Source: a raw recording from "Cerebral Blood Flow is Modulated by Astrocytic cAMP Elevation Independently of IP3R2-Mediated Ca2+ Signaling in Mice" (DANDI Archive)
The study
The authors ask whether raising cAMP in mouse cortical astrocytes changes vessel diameter, and whether this needs calcium release through IP3R2. Astrocytes express bPAC, a bacterial enzyme that makes cAMP under blue light, delivered by AAV. Control mice, IP3R2 knockouts, startle and whisker stimulation serve as comparisons.

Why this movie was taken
It is one of several recordings of astrocyte calcium in bPAC and control mice given a 25 ms blue-light pulse. This is a bPAC male, 10 weeks old, under ketamine-xylazine, with somatosensory cortex seen from above by one-photon macroscope. Left: fluorescence of a red astrocyte calcium indicator (brighter when calcium rises); vessels are dark and single cells are not resolved. Right: smoothed brightness change from the first 14 s (mid-grey none, white brighter, black dimmer; ±20.8%). The pulse is expected at about 14 s, a time taken from the study's other recordings; it is not stored in this file. Each frame averages 3 raw frames (0.6 s); the 89.4 s clip is an excerpt. Blood volume, movement and bleaching also alter brightness and are uncorrected. Scale not recorded; the view may be rotated or mirrored.

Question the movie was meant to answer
Does indicator brightness change after the expected pulse time and, if so, when, where and in which direction?

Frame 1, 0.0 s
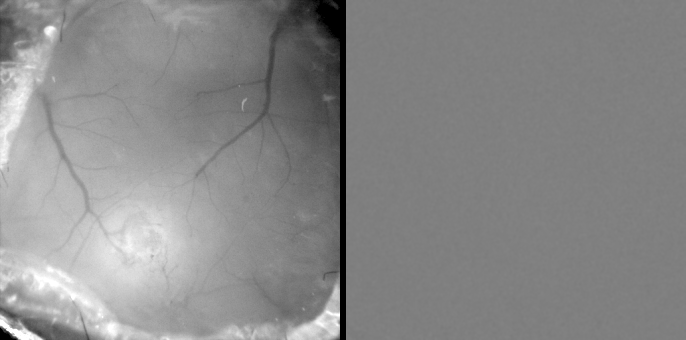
Astrocytes tile this mouse's somatosensory cortex, their fine processes contacting synapses and their endfeet wrapping vessels, so they can couple local activity to blood flow. Their indicator gives a diffuse glow that pools many cells and their processes; two large surface vessels and their branches stand out dark because blood carries no indicator and haemoglobin absorbs light. The brightest tissue, a halo around a mottled patch near the end of one large vessel's branches, probably marks dense viral expression or an injection site, perhaps with scarring, and need not mean higher calcium.

Astrocytes normally make cAMP when transmitters such as noradrenaline activate Gs-coupled receptors, and release calcium from the endoplasmic reticulum largely through IP3R2 after Gq signalling. bPAC bypasses the receptors: blue light makes it convert ATP to cAMP inside the astrocytes. The pulse expected near 14 s therefore asks whether cAMP alone moves astrocyte calcium; its dependence on IP3R2 needs the knockout mice.

For now the network is at rest, about 14 s before that pulse. The change map is almost uniformly mid-grey, with no local calcium event at this scale, although this frame belongs to its own baseline. Ketamine-xylazine probably helps keep it quiet, since xylazine lowers noradrenaline release.

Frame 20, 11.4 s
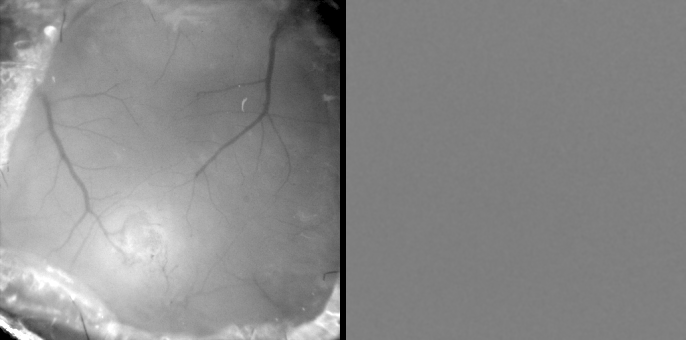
The astrocyte network stays at rest through these 11 s: the change map remains evenly mid-grey, with only a faint field-wide flicker, and no patch brightens, dims or spreads. The vessels also keep their course and apparent width, so neither a large blood-volume shift nor movement is evident that could imitate or hide a calcium signal.

This quiet holds only for the pooled signal. In other two-photon work, single astrocytes show small calcium transients in their fine processes even at rest; if those occur here, they are probably too small and unsynchronised to survive averaging over many cells. What is missing is a coordinated rise, the kind noradrenaline release drives in awake mice.

The flatness also argues against fast bleaching or drift, although these frames help define their own baseline. Any sustained change well beyond this flicker after about 14 s would therefore stand out, though blood volume could still contribute to it.

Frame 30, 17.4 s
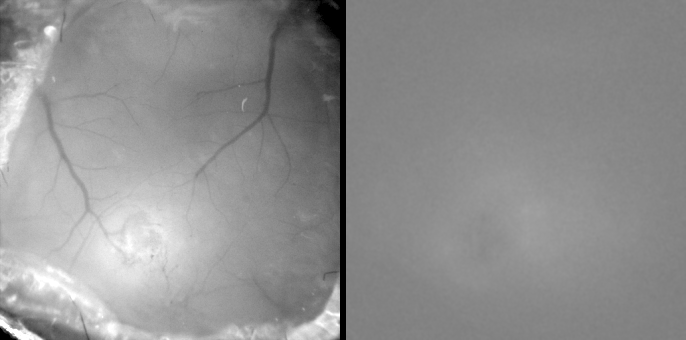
The astrocytes now appear to raise their calcium together, most strongly around the mottled patch. The change map stays flat past the expected pulse until about 16 s, then brightens by 17.4 s as a broad, uneven ring: nearly 5% on the flank facing the middle of the cortex, about 3% on the opposite flank and 1 to 2% across much of the field. This is beyond the earlier flicker.

If the pulse came near 14 s, the lag of about two seconds suits a biochemical chain better than a direct light effect on the indicator; in two control mice from the same dataset, nothing rises at this time. bPAC builds up cAMP, which then probably promotes store release through IP3R2, though this movie cannot test that step. A later pulse would shorten the lag.

The ring probably follows where bPAC and indicator are both well expressed. The patch's centre does respond, but by about 2%, half of the leading flank. That fits the suspected scarring, although indicator near saturation or light scattered from the ring could look the same. Vessels show no width change, but falling blood volume could also brighten tissue by reducing absorption.

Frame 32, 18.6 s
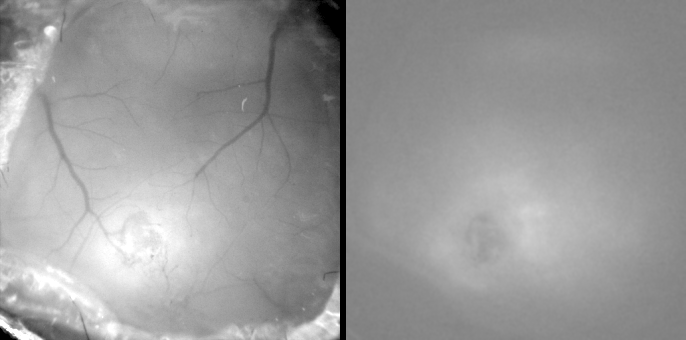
The astrocytes' calcium rise is now building steeply. In 1.2 s the flank of the patch facing the middle of the cortex climbs from nearly 5% to about 12% above baseline and the opposite flank from about 3% to 7%, each step larger than the last. The rise strengthens mostly in place, while tissue farther out lifts by 3 to 6%. A faint separate band appears near the far edge, no stronger than its surroundings; a similar band lies in the same place in other bPAC mice, so anatomy or optics may set its outline. Tissue farther out starts less than about a second behind the leading flank. With no clear travelling front, many astrocytes are probably responding in parallel, each to its own cAMP, rather than passing a wave between neighbours.

The steepness suggests amplification: released calcium sensitises IP3 receptors to release more. In other work, bPAC keeps making cAMP after a brief flash, its activity fading with a time constant of about 10 s (PMC8522238), so cAMP may still be accumulating.

The patch's centre is about 6% up, half of the leading flank. Some cells there probably respond, though light scattered from the ring could contribute. The vessels keep their width, and the change does not follow their branches, making blood volume a less likely main cause.

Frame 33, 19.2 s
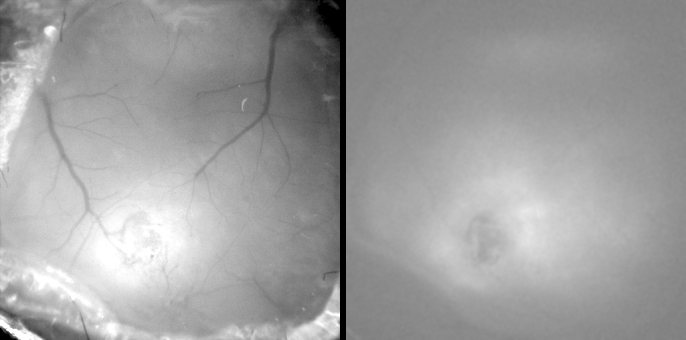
The astrocytes' calcium rise holds its pace but no longer accelerates: in 0.6 s the flank facing the middle of the cortex gains another 3 to 4%, from about 12% to 15% above baseline, slightly less than the step before, and the halo now looks brighter even in the raw fluorescence. The ring fills in on all sides of the patch and the weaker surrounding lift grows with it, but the strongest site stays put, again favouring parallel responses over a travelling wave. No plateau yet means calcium release still outpaces pumping back into the stores and out of the cells. In other cells cAMP makes IP3R2 more sensitive to IP3, both through protein kinase A and, where cAMP is locally high, directly (PMC5471599), which is one plausible route here.

The patch's centre also rises, but lags at about half the flank's change, with darker strands matching its mottling. Bright, unresponsive material there could dilute the fractional change, so weak calcium release is not the only reading. Vessels keep their position and width.

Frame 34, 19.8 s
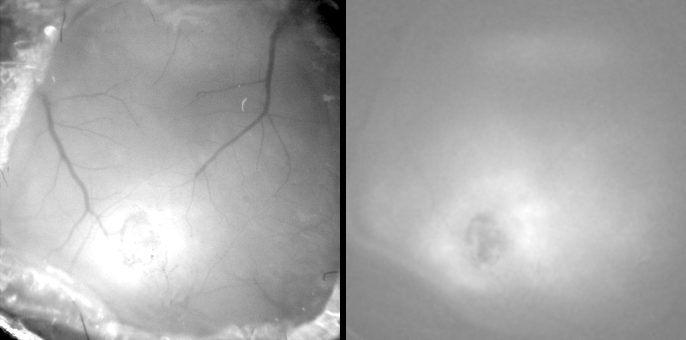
The astrocytes' calcium is still rising without a plateau: the flank facing the middle of the cortex gains another 3 to 4% in 0.6 s, reaching about 19% above baseline. That equals the previous step, so the rise is now steady rather than accelerating. The strongest spots stay where they were, while a weaker focus on the opposite flank, about 14% up, becomes distinct and the surrounding lift grows. Several sites intensifying in place again suggest local groups of astrocytes differing in bPAC, indicator or store content, rather than one source recruiting neighbours.

A near-constant climb would fit cAMP still driving release, with the stores not yet limiting, though slow indicator binding could smooth a briefer burst. The patch's centre rises too but keeps lagging. The flank now nears the map's upper limit and the raw halo looks almost white, so a later apparent plateau there might be clipping rather than calcium levelling off. If endfeet share this rise, it has not yet produced a visible change in vessel width.

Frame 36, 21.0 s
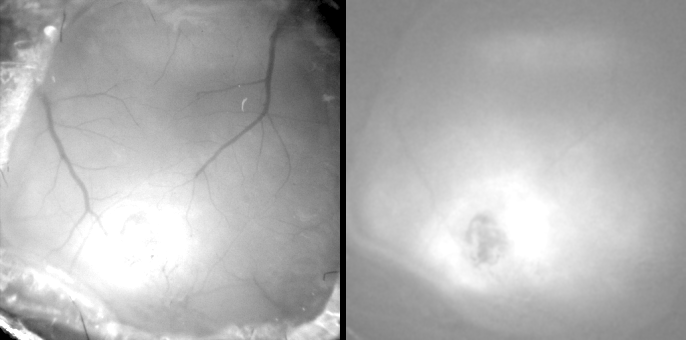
The astrocytes' calcium rise continues and takes in more tissue: the flank facing the middle of the cortex passes the map's limit (about 21%) by 20.4 s, and by 21.0 s much of that side is at the limit, with the opposite flank close behind. The white area's growth need not mean a spreading wave, because surrounding tissue, already partly raised, keeps climbing in place. Release therefore still outpaces clearance in this surround, probably driven by persisting cAMP; the clipped flank can no longer show whether it is slowing. The patch's centre also climbs, but still lags well behind.

The two large vessels now emerge as faint lines of weaker increase, qualifying my earlier remark that the change ignores vessel branches. Indicator-free blood over responding astrocytes could dilute the rise there, but slight dilation, absorbing more light, would look similar. No width change is evident in the raw view, so vessel response remains unresolved.

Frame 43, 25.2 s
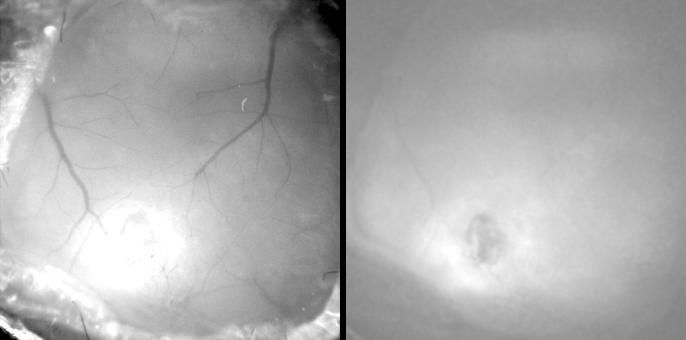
The astrocytes' calcium rise has peaked and turned over: clearance now outpaces release. The area at the map's limit is largest around 22.2 s, roughly 8 s after the expected pulse, then shrinks until both flanks are mostly below it by 25.2 s. Clipping hides the true peak height, but the fall back into range shows a real loss of brightness. Tissue farther out and the far band also fade, so the turn is widespread.

The flank facing the middle of the cortex, first to rise, falls sooner; the opposite flank peaks slightly later and is now brightest. Local groups therefore seem to run at different speeds, perhaps with different cAMP levels or stores.

Pumps are probably refilling stores while calcium-inhibited IP3 receptors, partial store depletion and waning cAMP reduce release. Rising blood volume could also darken the tissue, but the vessels show no clear widening. The patch's centre changes less than its flanks, both rising and falling.

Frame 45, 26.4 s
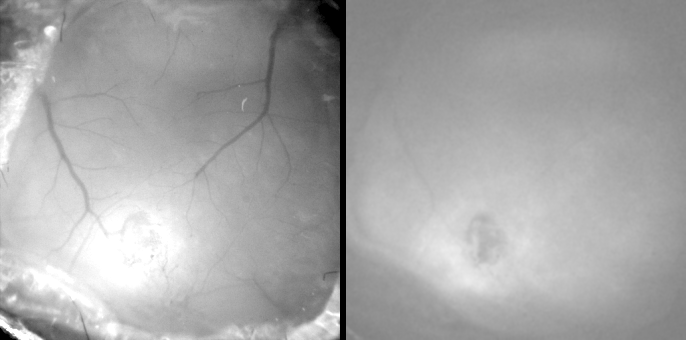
The astrocytes go on clearing calcium everywhere at once, more slowly than it rose. The flank facing the middle of the cortex, already within the map's range, loses about 4% over 1.2 s, whereas it had gained nearly that much in half the time. The opposite flank falls by about 3% but remains the highest, at about 16% above baseline, and the saturated halo in the raw view shrinks. The surround and far band fade in place, with no new focus or retreating front, as expected if each local group recovers by itself.

A fast rise and slower fall suit store release opposed by pumps of limited capacity, perhaps with some release continuing while phosphodiesterases break down cAMP. Slow unbinding of calcium from the indicator could also stretch the decline.

The patch's centre falls too, by 2 to 3%, but less than its flanks, so its contrast with the ring shrinks. Vessels keep their apparent width, although a diffuse increase in capillary blood could still contribute to this widespread fading.

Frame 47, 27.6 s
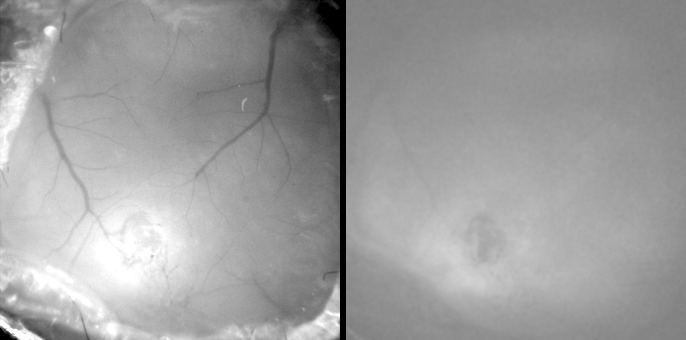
The astrocytes keep lowering their calcium across the cortex, and the recovery is not yet slowing. Both flanks of the patch lose roughly another 3 to 4% in 1.2 s, with the larger drop after 27.0 s. The opposite flank stays highest, at about 12 to 13% above baseline, while the far band has nearly merged into a surround only a few percent up. No site rekindles.

Pumps acting alone should slow as calcium falls, so a steady decline suggests that residual release is also shutting off, probably as cAMP is broken down and IP3 receptors close. Added blood darkening the tissue could give the same shape. The large vessels remain only faint lines of weaker change with no clear widening, so this movie cannot separate the two.

The patch's centre falls less than its flanks, so the contrast between them keeps fading, as expected if much of its light comes from poorly responding material.

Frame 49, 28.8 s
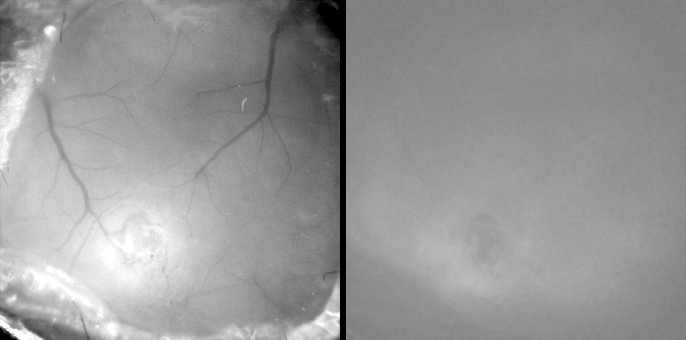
The astrocytes are now nearing their resting calcium in the outlying cortex, while those around the patch still have a way to go. The opposite flank loses roughly another 3 to 4% in 1.2 s, to about 8 to 9% above baseline, and the flank facing the middle of the cortex falls to about 6%. The far band has all but vanished. Sites that rose most generally keep the larger residue, as expected if each group clears its own load, probably by pumping calcium back into stores and out of the cell as cAMP-driven release wanes.

The faint vessel lines fade in proportion to the surrounding rise. That favours my earlier dilution reading, since lasting dilation should have left them darker than baseline, though a small, brief dilation could be missed. Nor does any tissue clearly dip below baseline, so there is no sign yet of a blood-volume overshoot. The patch's centre also falls, by 2 to 3% to about 5%, so it shares the recovery of the tissue around it.

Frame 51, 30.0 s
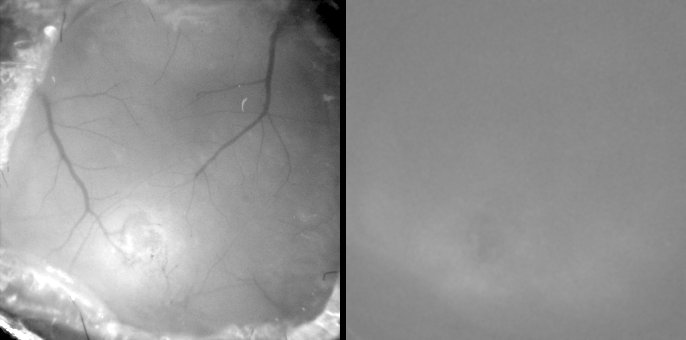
The astrocytes around the patch have now shed most of their calcium load, and those in the outlying cortex are within a percent or two of rest, about 16 s after the expected pulse. The opposite flank drops by about another 3% in 1.2 s, to about 5 to 6% above baseline. The flank facing the middle of the cortex is under 4% up, and the patch's centre, about 3% up, now barely differs from that side.

The residue keeps its place, so the responding groups are still recovering in parallel. The fall is beginning to taper: the flank facing the middle of the cortex lost nearly 4% per 1.2 s earlier in the decline and now loses 2 to 3%. Simple pump clearance should taper like this as calcium nears rest, although cAMP-driven release may still be shutting down as well. Rising capillary blood volume could add some darkness; a drop below baseline would favour that, or calcium undershooting, and none is visible yet. The faint vessel lines have almost gone, with no clear width change.

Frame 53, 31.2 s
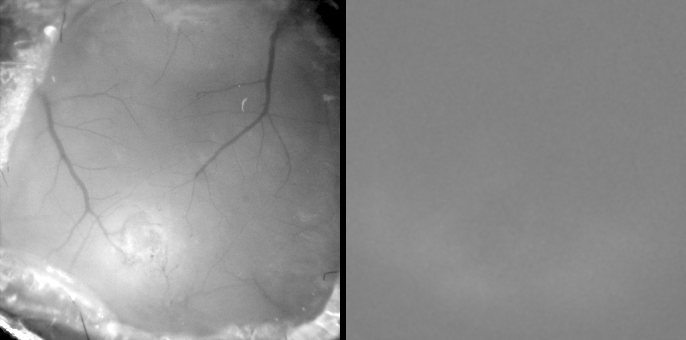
The astrocytes have almost returned to resting calcium, about 17 s after the expected pulse. The opposite flank falls by roughly another 2 to 3%, leaving it only about 3% above baseline, while the flank facing the middle of the cortex and the patch's centre, both about 1.5% up, now nearly blend into the surround.

The decline keeps tapering, as pumps should produce when calcium nears rest and cAMP-driven release closes down. No tissue clearly drops below baseline, so an overshoot in blood volume or a calcium undershoot still has no support, though a smaller haemodynamic share could be hidden in the fall.

The ring thus took about 6 s to rise and 9 s to come down, a single transient without a second surge. Fading of the centre's outline also suggests that its weak contrast reflected a smaller response, not lasting local darkening. The large vessels keep their apparent width.

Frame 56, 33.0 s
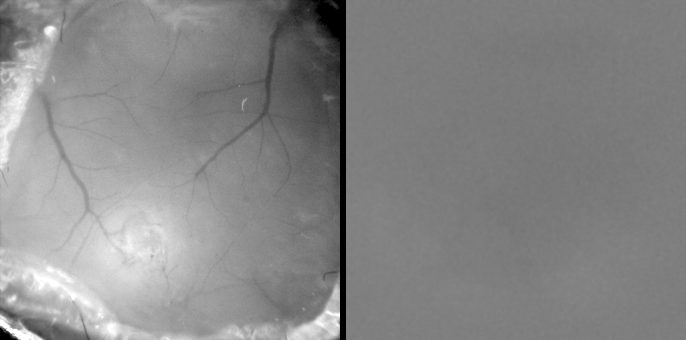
The astrocytes have essentially reached resting calcium, about 19 s after the expected pulse, and the signal may be starting to pass below it. The last lift on the opposite flank fades over 1.8 s to within about 1% of baseline. The flank facing the middle of the cortex and the outlying tissue, among the first to recover, are now about 1% below their starting level.

That dip exceeds the earlier flicker and develops gradually and broadly, but it is not yet a calcium undershoot: by this time two control mice, which show no rise at all, have drifted down by 0.7 to 0.8%, probably through slow bleaching. If it deepens beyond that, pumps may be holding calcium below its starting level while stores refill and IP3 receptors recover, or a diffuse rise in blood volume may be absorbing more light. The dip does not trace the large vessels, which keep their apparent width; that argues against marked dilation there, but not against added capillary blood.

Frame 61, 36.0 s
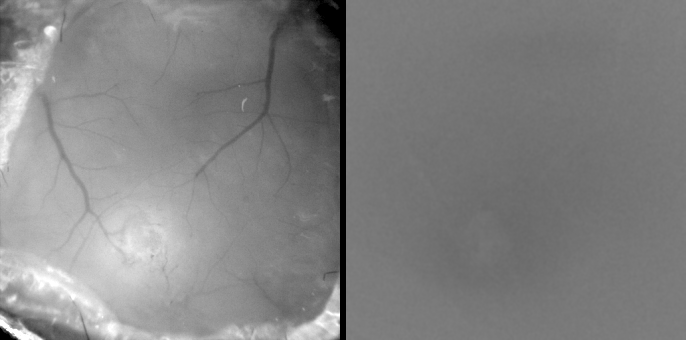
The astrocytes' signal has now clearly dropped below its starting level, so the possible dip of the last note is an undershoot. Over 3 s it deepens gradually, without a sudden step, to roughly 3% below baseline in a ring around the patch and 1 to 2% in much of the surround. The patch's centre is relatively spared, and the far band dims faintly too.

The undershoot thus largely repeats the map of the rise. That suggests the responding astrocytes are holding calcium below rest, probably because pumps and store refilling outlast cAMP-driven release, or IP3 receptors remain less responsive.

Increased capillary blood near those astrocytes could produce the same map, particularly if the suspected scar has few vessels. A stretch of one large vessel now shows as a faint line of lesser dimming, as expected from indicator-free blood and opposite to what dilation there should do. Bleaching alone would not readily explain this late onset.

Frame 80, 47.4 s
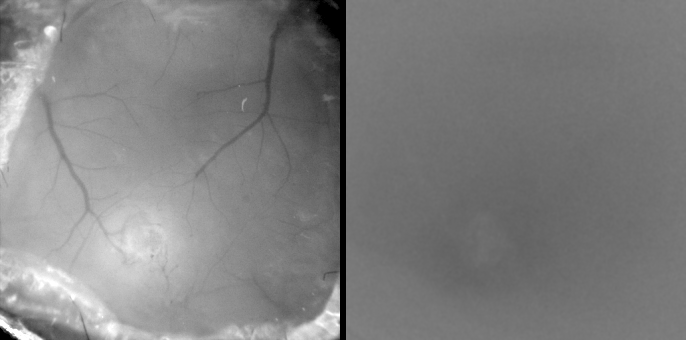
The astrocytes' signal settles into a sustained undershoot instead of rebounding. The ring around the patch dims slightly more until about 40 to 42 s, to roughly 4% below baseline, then changes little through 47.4 s. The surround stays about 2 to 3% down and the patch's centre remains relatively spared. No site brightens again, so there is no second calcium surge.

The signal has now been low for about as long as the whole transient lasted. A brief pump overshoot should have begun to relax, so if this is calcium, pumping and release have probably settled at a new balance, perhaps with slow store refilling or IP3 receptors still less responsive. Lasting extra capillary blood fits equally well. Slow drift, probably bleaching, adds to the field-wide part: two control mice without any rise are 1 to 1.5% down by now, which could account for up to about a third of the ring's dip and around half of the surround's.

The faint line of lesser dimming along the large vessel persists at a steady, small level. It scales with the tissue around it as it did during the rise, which fits indicator-free blood rather than dilation there, but says nothing about capillaries. The large vessels show no width change.

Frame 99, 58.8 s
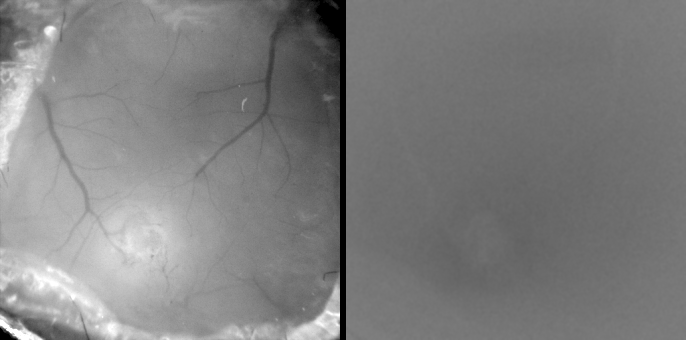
The astrocytes' signal holds its undershoot through 58.8 s, about 45 s after the expected pulse. The ring stays roughly 4% below baseline and the surround 2 to 3% below, with no marked rebound and no new calcium surge. Whatever keeps the signal low therefore lasts well beyond the transient itself, which makes a brief pump overshoot less likely. A lasting shift in the balance of release and pumping, such as slow store refilling, remains possible, as does persistent extra capillary blood.

The one slow trend is that the ring loses a little of its distinctness. It brightens by about 0.2% while the patch's centre and the surround hold level, so the ring's contrast with both shrinks slightly. Control mice keep drifting down over the same interval, by roughly 0.6%, so holding level, or rising slightly, against such a drift suggests that the most responsive tissue is beginning to recover. This is a small effect and the comparison is between different animals.

The faint line along one large vessel persists, and the vessels show no clear width change.

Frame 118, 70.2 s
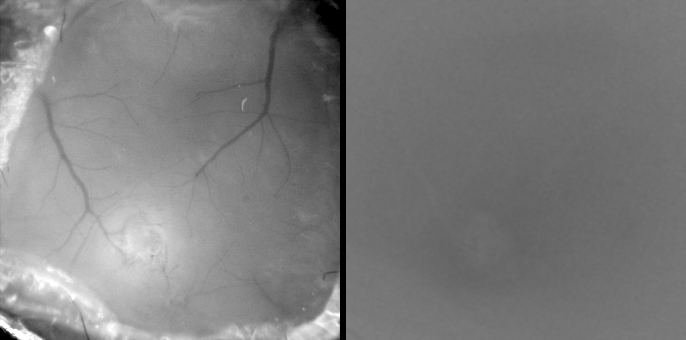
The astrocytes' signal stays in its undershoot through 70.2 s, about 56 s after the expected pulse, with no second calcium surge. The ring remains roughly 4% below baseline and hardly changes, while the surround dims from about 2.5% to 2.9% below and the patch's centre by a smaller 0.1 to 0.2%. The difference between ring and surround has narrowed from about 1.7% near 47 s to 1.2%.

The low signal is therefore becoming less specific to the tissue that responded most. A field-wide process probably now adds to the dimming; slow bleaching is the likeliest, since control mice drift down by 0.2 to 0.4% over the same interval. Because the ring does not share that drift, its astrocytes are probably recovering slowly underneath it, as expected if stores refill and IP3 receptors regain their sensitivity, or if extra capillary blood near them drains away. My earlier match between undershoot and rise thus applies best to its first part. The large vessels show no clear width change.

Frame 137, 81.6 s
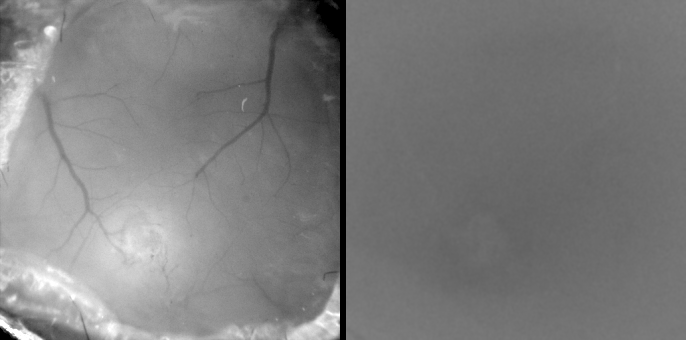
The astrocytes' signal stays in its undershoot through 81.6 s, about 67 s after the expected pulse, with no second calcium surge and no clear return toward baseline. The ring remains roughly 4% below its starting level and the surround about 3% below; differences between neighbouring frames are only flicker.

The patch's centre does not dim clearly further and still stands out faintly from the ring. The surround also dims little, so this interval alone adds little evidence of a field-wide process. Control mice, however, still drift down by another 0.2 to 0.4% here, so a steady level may hide a slow recovery offsetting that drift, and the ring's extra dimming relative to the surround does shrink slightly again, to about 1%. A stable balance of calcium release and pumping, or persistently raised capillary blood, would also look steady, and brightness alone cannot separate them. The large vessels show no clear width change, but capillaries are not resolved.

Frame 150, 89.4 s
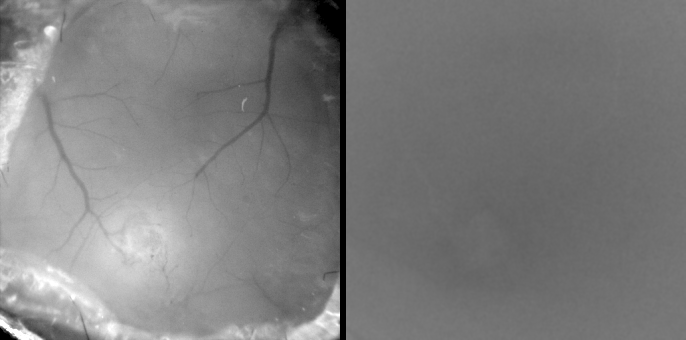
The astrocytes' signal ends the clip below its starting level, about 75 s after the expected pulse. The ring stays roughly 4% below baseline, the surround about 3%, and the patch's centre stands out only faintly; nothing between 81.6 and 89.4 s exceeds the flicker. No second calcium surge appears. By now, though, control mice given the same pulse have drifted about 2.5 to 3% down in the central cortex, so most of the remaining field-wide dimming is probably bleaching. The part peculiar to the ring, its difference from the surround, has fallen from about 1.7% to 1% since 47 s, so the undershoot has probably recovered in part.

The sequence is therefore one large, widespread rise, visible from about 16 to 17 s, strongest around the patch and largest near 22 s, followed by return to baseline by about 33 s and a small dip. The rise fits cAMP-triggered calcium release in many astrocytes at once: two control mice show none, which argues against light alone, but the route needs the IP3R2 knockouts. The dip is less certain: lower resting calcium and extra capillary blood both remain possible beneath the drift. The large vessels show no width change.

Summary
Astrocytes store calcium in the endoplasmic reticulum and release it largely through IP3 receptors, while pumps return it. Blue light makes bPAC produce cAMP inside these cells, bypassing their receptors. Here the pooled astrocyte signal stayed at rest until about 16 s, then rose over much of the cortex, most strongly in a ring around the mottled patch. By 19.8 s the flank facing the middle of the cortex was about 19% above baseline and the opposite flank about 14%. The ring passed the map's limit from about 20.4 s, and the clipped area was largest near 22 s. Sites intensified mostly in place, so many astrocytes probably responded in parallel, each to its own cAMP. The signal then fell more slowly, as expected when pumping outlasts waning release, and reached baseline by about 33 s. It dipped to roughly 3% below by 36 s and stayed about 4% low in the ring to 89.4 s, without a second surge; slow drift, also seen in controls, makes up much of the later part. The large vessels kept their width to within about 1%.

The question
Yes: indicator brightness changes after the expected pulse, first up and then slightly down. The frames to 11.4 s are flat; the rise appears by 17.4 s, is strong at 19.8 s, is fading at 28.8 s and has gone by 33 s. It is widespread but strongest around the patch, whose centre responds less. The 36.0 s and 89.4 s frames show the dip. The movie answers when, where and in which direction clearly, but only partly in detail: clipping hides peak height, and the pulse time is inferred, so latency is uncertain. Two control mice given the same pulse show no rise, which supports bPAC rather than light as the cause; whether IP3R2 carries it needs the knockouts.

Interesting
First, the signal undershoots in much the same map as the rise. Responding astrocytes may hold calcium low while stores refill, or capillary blood may have increased. Control mice drift down too, by about 1% at 40 s and 2.5 to 3% at the end, so the later dimming is probably mostly bleaching, while the ring's extra dimming relative to the surround shrinks from 1.7% to 1%. I am confident of an early dip beyond drift, fairly confident that it partly recovers, and unsure of its cause. Simultaneous haemoglobin imaging and a calcium-insensitive red protein would separate calcium, blood and bleaching.

Second, the flank facing the middle of the cortex rises and recovers sooner than the opposite flank. Local groups may differ in bPAC level, stores or cAMP breakdown, or light may have been uneven. I am fairly confident of the timing. Mapping bPAC in tissue and varying light dose or blocking phosphodiesterases would test this.

Third, the patch's centre is bright but responds less, about half as much as the leading flank during the rise. Scarred or reactive astrocytes, indicator near saturation or unresponsive bright material could explain it. I am confident of the pattern, unsure of its cause. GFAP staining and two-photon imaging of single cells there would help.

